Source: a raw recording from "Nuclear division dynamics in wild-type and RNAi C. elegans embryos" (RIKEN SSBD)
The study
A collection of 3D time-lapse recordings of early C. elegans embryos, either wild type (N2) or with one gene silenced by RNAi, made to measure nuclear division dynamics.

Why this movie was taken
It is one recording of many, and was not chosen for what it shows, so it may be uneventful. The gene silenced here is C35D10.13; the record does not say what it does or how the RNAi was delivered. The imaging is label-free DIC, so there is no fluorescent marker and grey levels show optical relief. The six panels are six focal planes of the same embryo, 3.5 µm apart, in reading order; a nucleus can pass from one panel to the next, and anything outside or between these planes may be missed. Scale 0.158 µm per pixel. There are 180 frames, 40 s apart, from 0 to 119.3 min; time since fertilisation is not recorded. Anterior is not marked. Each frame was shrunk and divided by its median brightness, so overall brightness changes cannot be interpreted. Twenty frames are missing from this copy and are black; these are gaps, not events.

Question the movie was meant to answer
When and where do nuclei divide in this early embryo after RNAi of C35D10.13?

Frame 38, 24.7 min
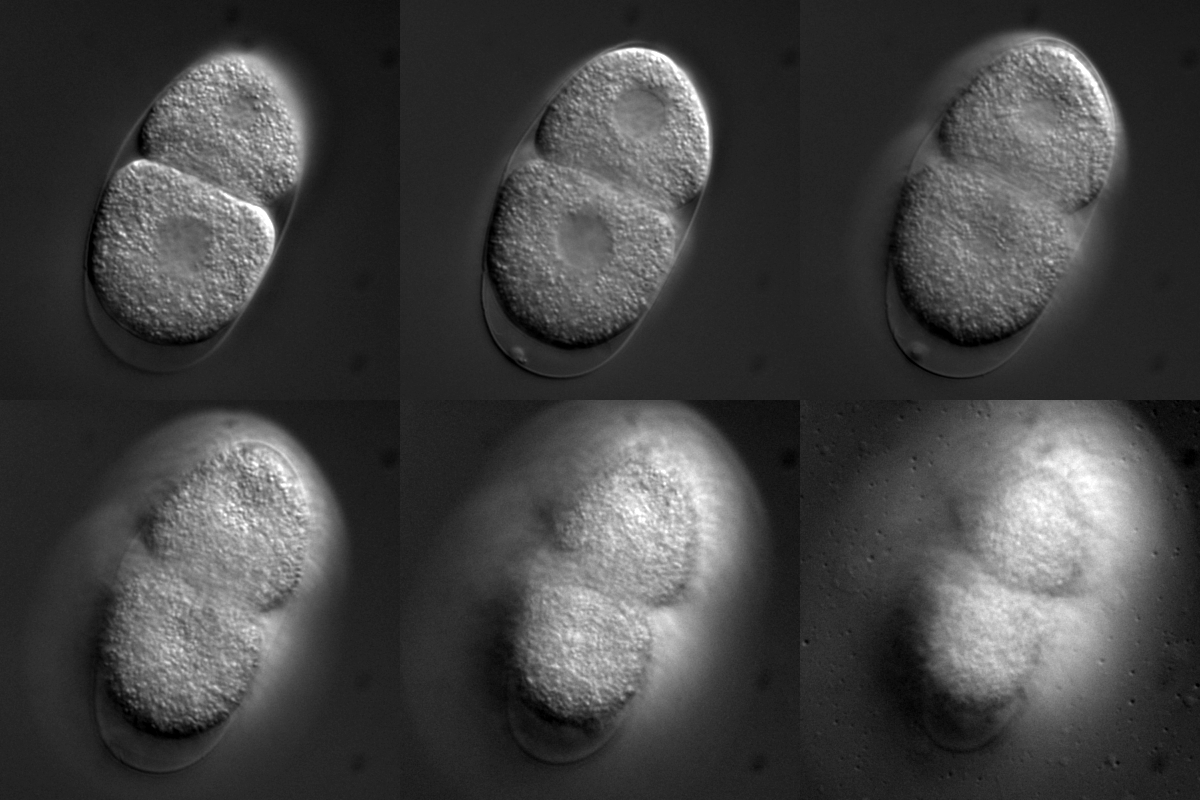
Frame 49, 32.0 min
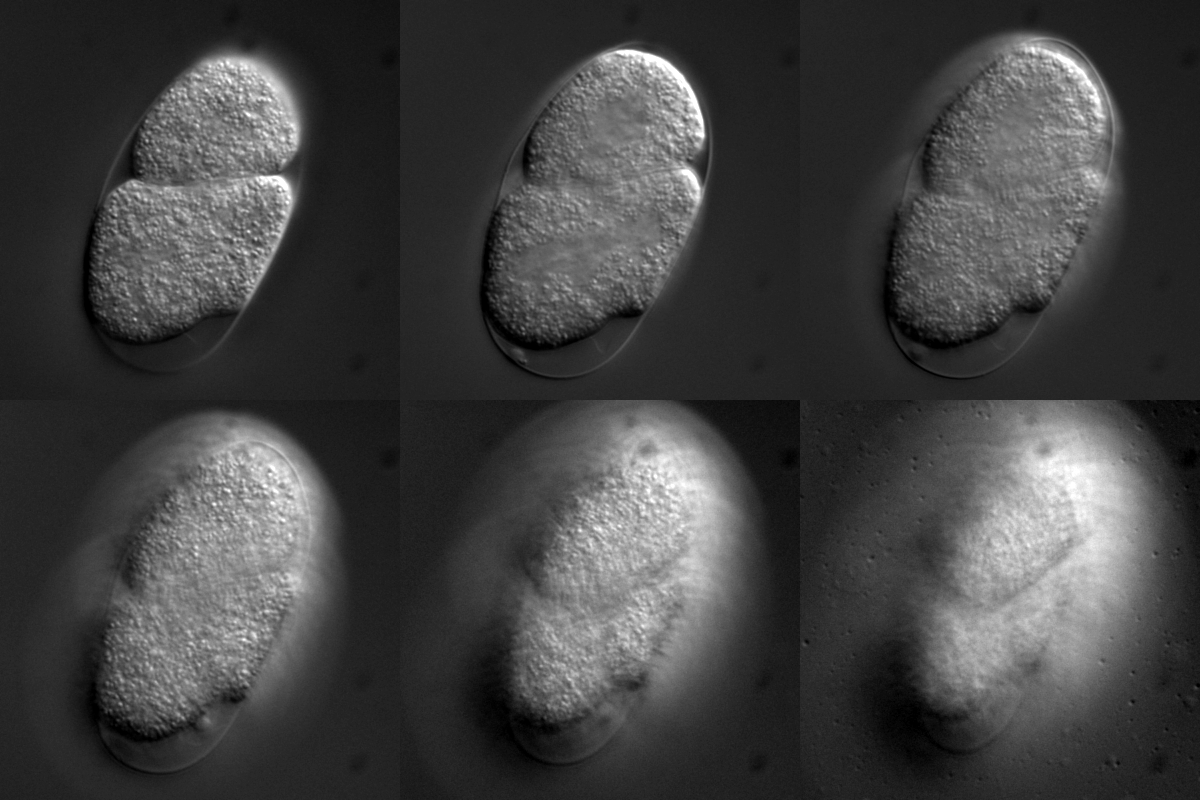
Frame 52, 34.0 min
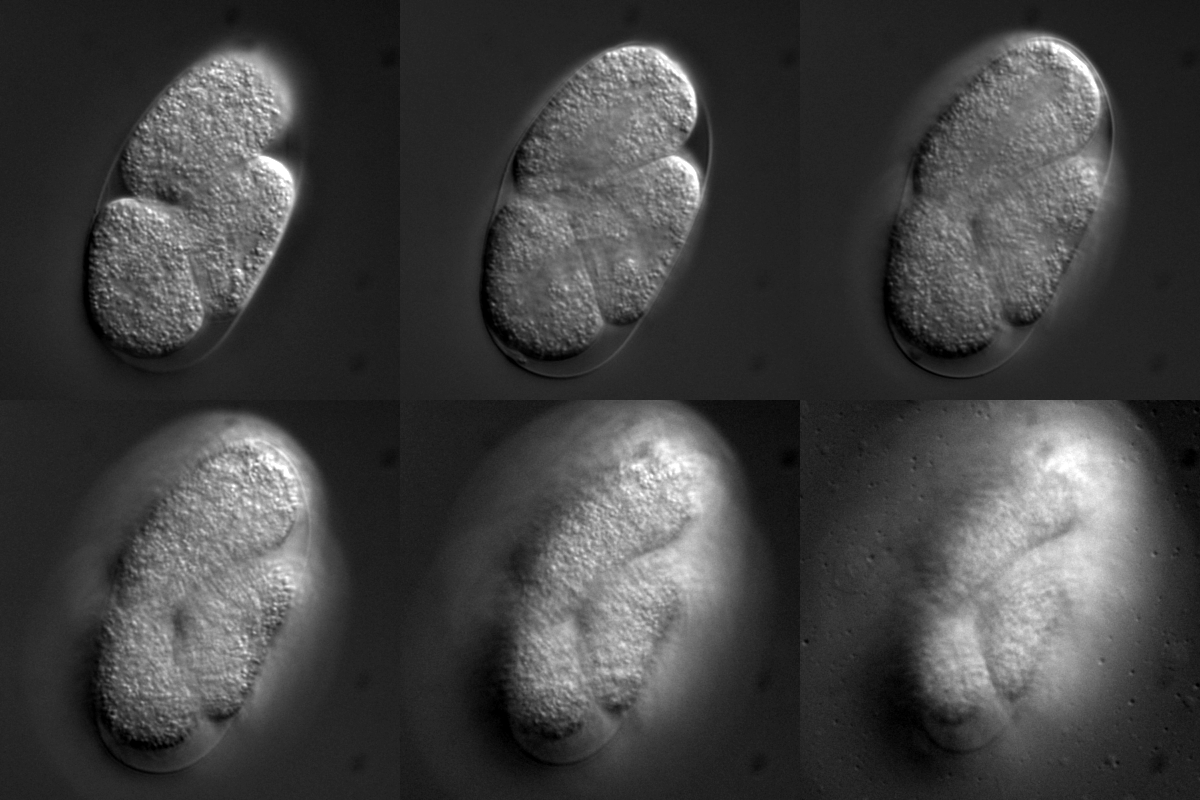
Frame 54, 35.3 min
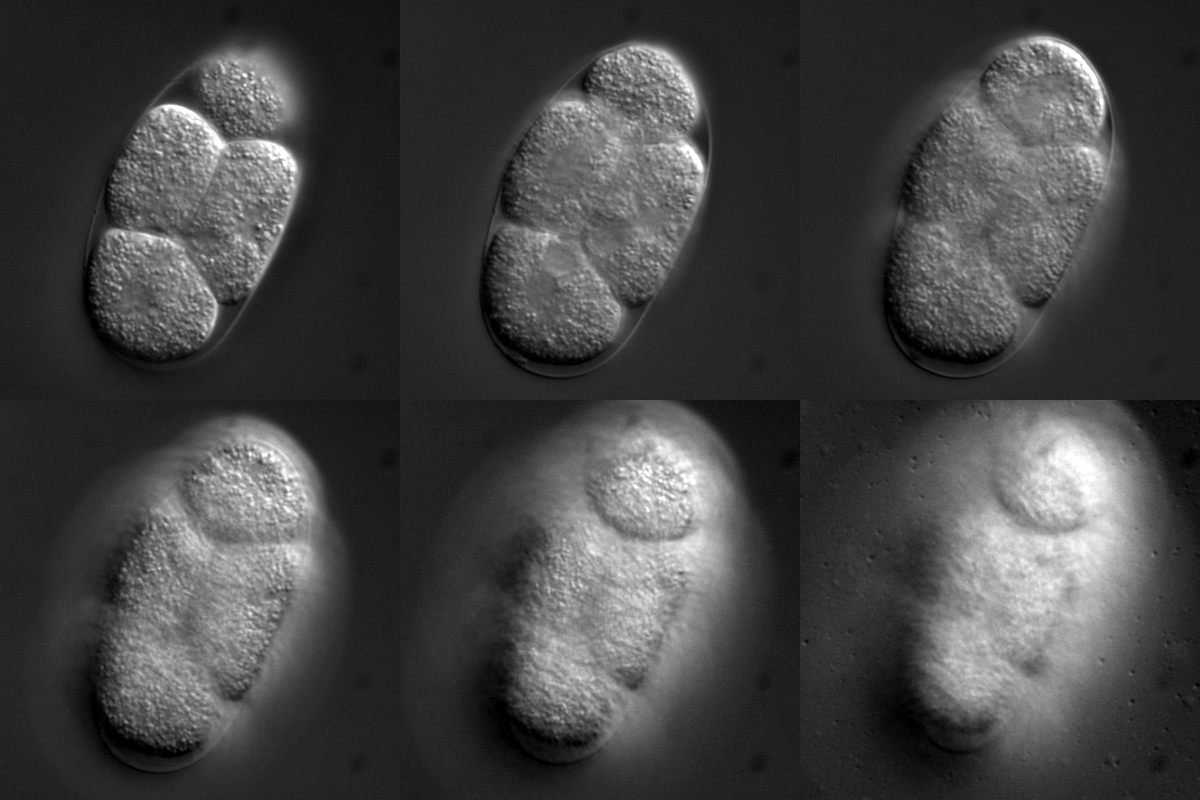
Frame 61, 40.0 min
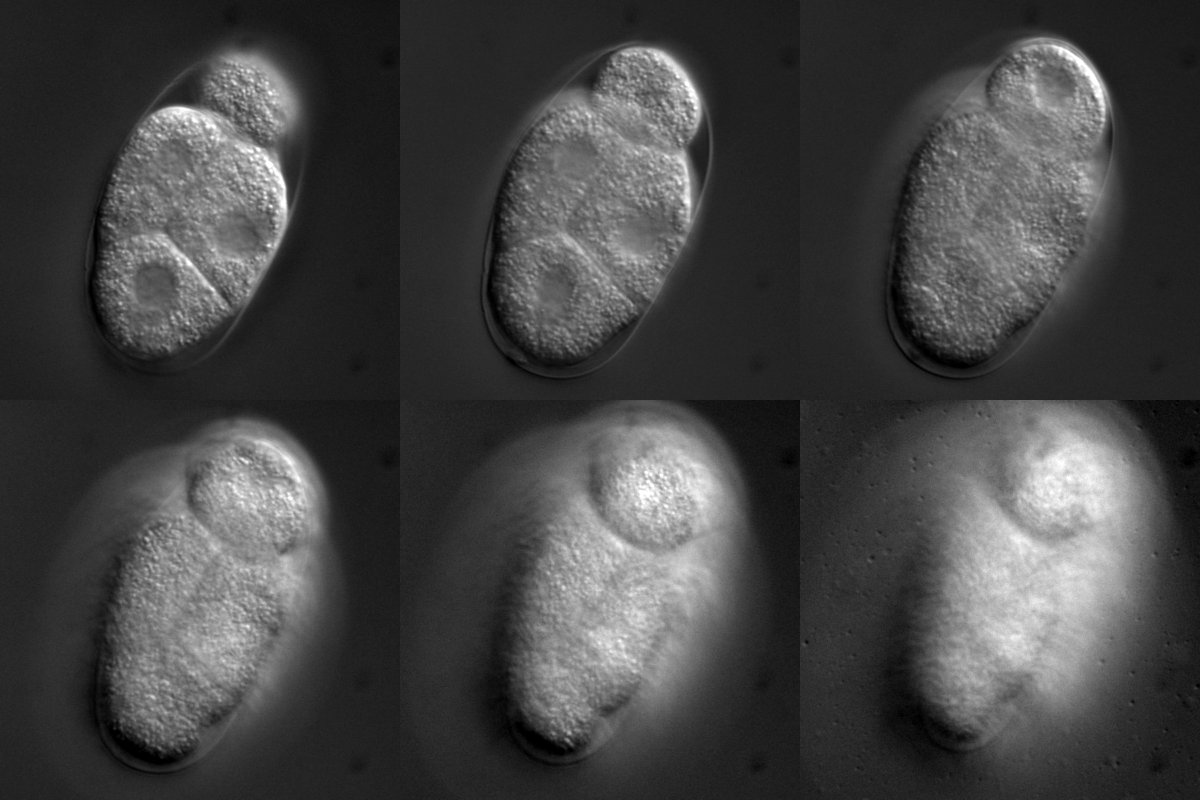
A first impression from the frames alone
AB cycles lengthen round by round while division order is kept. Seen: AB cleavage intervals are about 15, then 18.5, then 26-30 min. Two wild-type embryos recorded the same way gave about 13, 12-14 and 15 min, and another embryo with this RNAi gave about 12-13, 14 and 16 min. Pronuclear meeting to the first furrow took only about 9 min, so the early steps are not grossly arrested. Inference: the slowing grows with time, which suggests gradual cooling, photodamage, hypoxia, compression, or depletion of a maternal factor that becomes limiting, rather than a constant offset. Stronger silencing in this embryo is possible, but the faster sibling argues against a simple gene effect.

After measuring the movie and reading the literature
Embryo's divisions slow progressively after gene silencing
In one worm embryo with the gene C35D10.13 silenced, successive rounds of cell division took about 1.2, 1.4, 1.9 and 1.9 times as long as in four normal embryos; a second silenced embryo slowed later and less, but no normal embryos filmed on the same days exist here, so the cause is untested.

What cannot be tested comes first: there are no wild-type embryos from the same sessions, no temperature or light log and no measure of knockdown, so the cause of what follows is open.

A normal early worm embryo keeps a strict rhythm: its AB cells divide nearly together every 13-16 minutes. I timed these furrows in all six movies. Four of four wild-type embryos agreed closely, with mean intervals of 13.2, 13.4, 14.5 and 16.2 min. In the C35D10.13 RNAi embryo under question they were 15.5, 19.3, 27.2 and 30.0 min, or 1.18, 1.45, 1.88 and 1.86 times normal. The lengthening grows over three rounds, then levels off relative to wild type. An automatic fit of image motion agrees: this embryo is stretched about 2.2-fold late on (acceptable 2.0-2.35), against 0.975-1.05 in the four wild types. It does not detect the early 1.18-fold slowing. Missing frames, single-plane panels and brightness scaling cannot produce a growing shift of this size.

The slowing is not confined to AB. The P1-to-EMS interval is also about 1.4 times that of one wild type, the AB-to-P1 lag is almost unchanged, and the order AB, P1, ABa/ABp, EMS, P2 is kept. The later lineage was not traced.

The first reader took the other RNAi embryo to argue against a gene effect. By hand scoring its intervals are 13.1, 14.4, 16.6 and 22.2 min: close to normal for three rounds, then outside the wild-type 15.6-16.7. The automatic fit prefers a late stretch of 1.35 but also accepts none (1.0-1.4). This embryo is weak support at best. Two of two RNAi embryos and none of four wild types lengthen unusually by hand, a split that chance alone gives 1 time in 15, and file names suggest that wild type was filmed in 2003 and the RNAi embryos in 2004 and 2007.

Cooling would slow every lineage alike, but the target would need to fall from about 1.6 to 6 C below wild type; a closely matching set-up was kept at 22 C. Light damage, low oxygen and a sick mother remain open. A replication checkpoint should delay P1 more than AB, which is not seen.

The source paper was not found, nor any report on this gene. Slow early divisions are a known kind of result; the nearest paper opened concerns temperature (PMC12394406). What remains new is the round-by-round lengthening with this gene's RNAi, in one clear and one mild embryo. A gene effect is slightly less likely than not; same-day controls with logged temperature would settle it.

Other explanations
1. Gradual cooling. FOR: order preserved, similar slowing of AB and P1/EMS. With a published Q10 of 2.8 the target would need about 1.6, 3.6, 6.1, 6.0 C below N2 and the sibling 0, 0.7, 1.3, 3.1 C. AGAINST: a closely matching set-up recorded at 22 C, and it must occur in both RNAi sessions and no N2 session. No log. About 0.15.
2. Light damage, low oxygen or compression. FOR: grows with time, embryo-specific. AGAINST: 0 of 4 N2 on the same nominal protocol; no arrest. Dose and sealing cannot be seen. About 0.2.
3. Sick or old mother, non-specific to the gene. Not excluded. About 0.12.
4. Replication-stress checkpoint. Literature: delays P1 more than AB; here the AB-to-P1 lag is nearly unchanged. About 0.05.
5. Wrong cell matching or dropped frames. Rejected for the target: hand scoring and the automatic warp agree, no repeated frames. About 0.03.
Projection, averaging or excerpting: panels are single planes, not projections; brightness normalisation and shrinking cannot change timing; missing frames cost 1-2 frames (40-80 s), far below an excess of about 13 min. Only six planes are shown, so a division between planes could be missed and widens late midpoints, but would not create the shift. A wrong stated frame interval would give a constant factor, not a growing one.

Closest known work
Nearest opened: PMC12394406 (passages read): early embryonic cycles across ectotherms, C. elegans included, scale with temperature, Q10 about 2.8. Same: a whole-embryo clock slows. Different: steady temperatures, no RNAi of this gene, no round-by-round drift.
PMC5058509 (passages read): replication stress delays early C. elegans cycles unequally, P1 more than AB. Same: longer early cycles. Different: lineage-unequal, known cause.
PMC1175842 (passages read): closely matching 4D DIC method, 40 s for 2 h at 22 C. Same: recording design. Different: nuclear detection; no report on this gene in the passages read.
Listings only, not opened: PMC1343549 (anoxia arrests blastomeres; arrest, not graded lengthening); PMC1847674 (weak against strong RNAi of another gene gives different severities).
Left as new: the round-by-round lengthening with this gene's RNAi, in 1 clear and 1 mild embryo. No paper naming C35D10.13 was found, and the dataset's own paper could not be read.

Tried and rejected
Results against or not supporting the reading:
- Automatic warp does not separate the sibling from N2 (b 1.0-1.4 acceptable) and finds no early slowing in the target, so '1.2x slow from the start' rests on hand scoring only.
- The sibling's first three intervals are 0.99-1.14 of N2, so a strong consistent gene effect is not shown.
- Fourth interval in the target is no slower relative to N2 than the third (1.86, 1.88): 'keeps slowing each round' is rejected.
- The target's third-round motion burst (82.7 min) is weak and differs from the hand midpoint 78.5; using it gives intervals of 31.4 and 31.3 min.
Dropped:
- A nucleus-smoothness index did not follow rounds even in N2.
- NEBD-to-furrow time (about 2.7 min for AB in the target, about 1-1.7 in N2, about 3.5 for one later cell) cannot separate mitosis from interphase at 40 s with black frames f118-119.
- MS/E timing in N2: pictures ran out.
- The first reader's claim that the sibling argues against a gene effect: by hand scoring its last interval also lengthens (22.2 against 15.6-16.7 min), so it is weak support, not refutation.

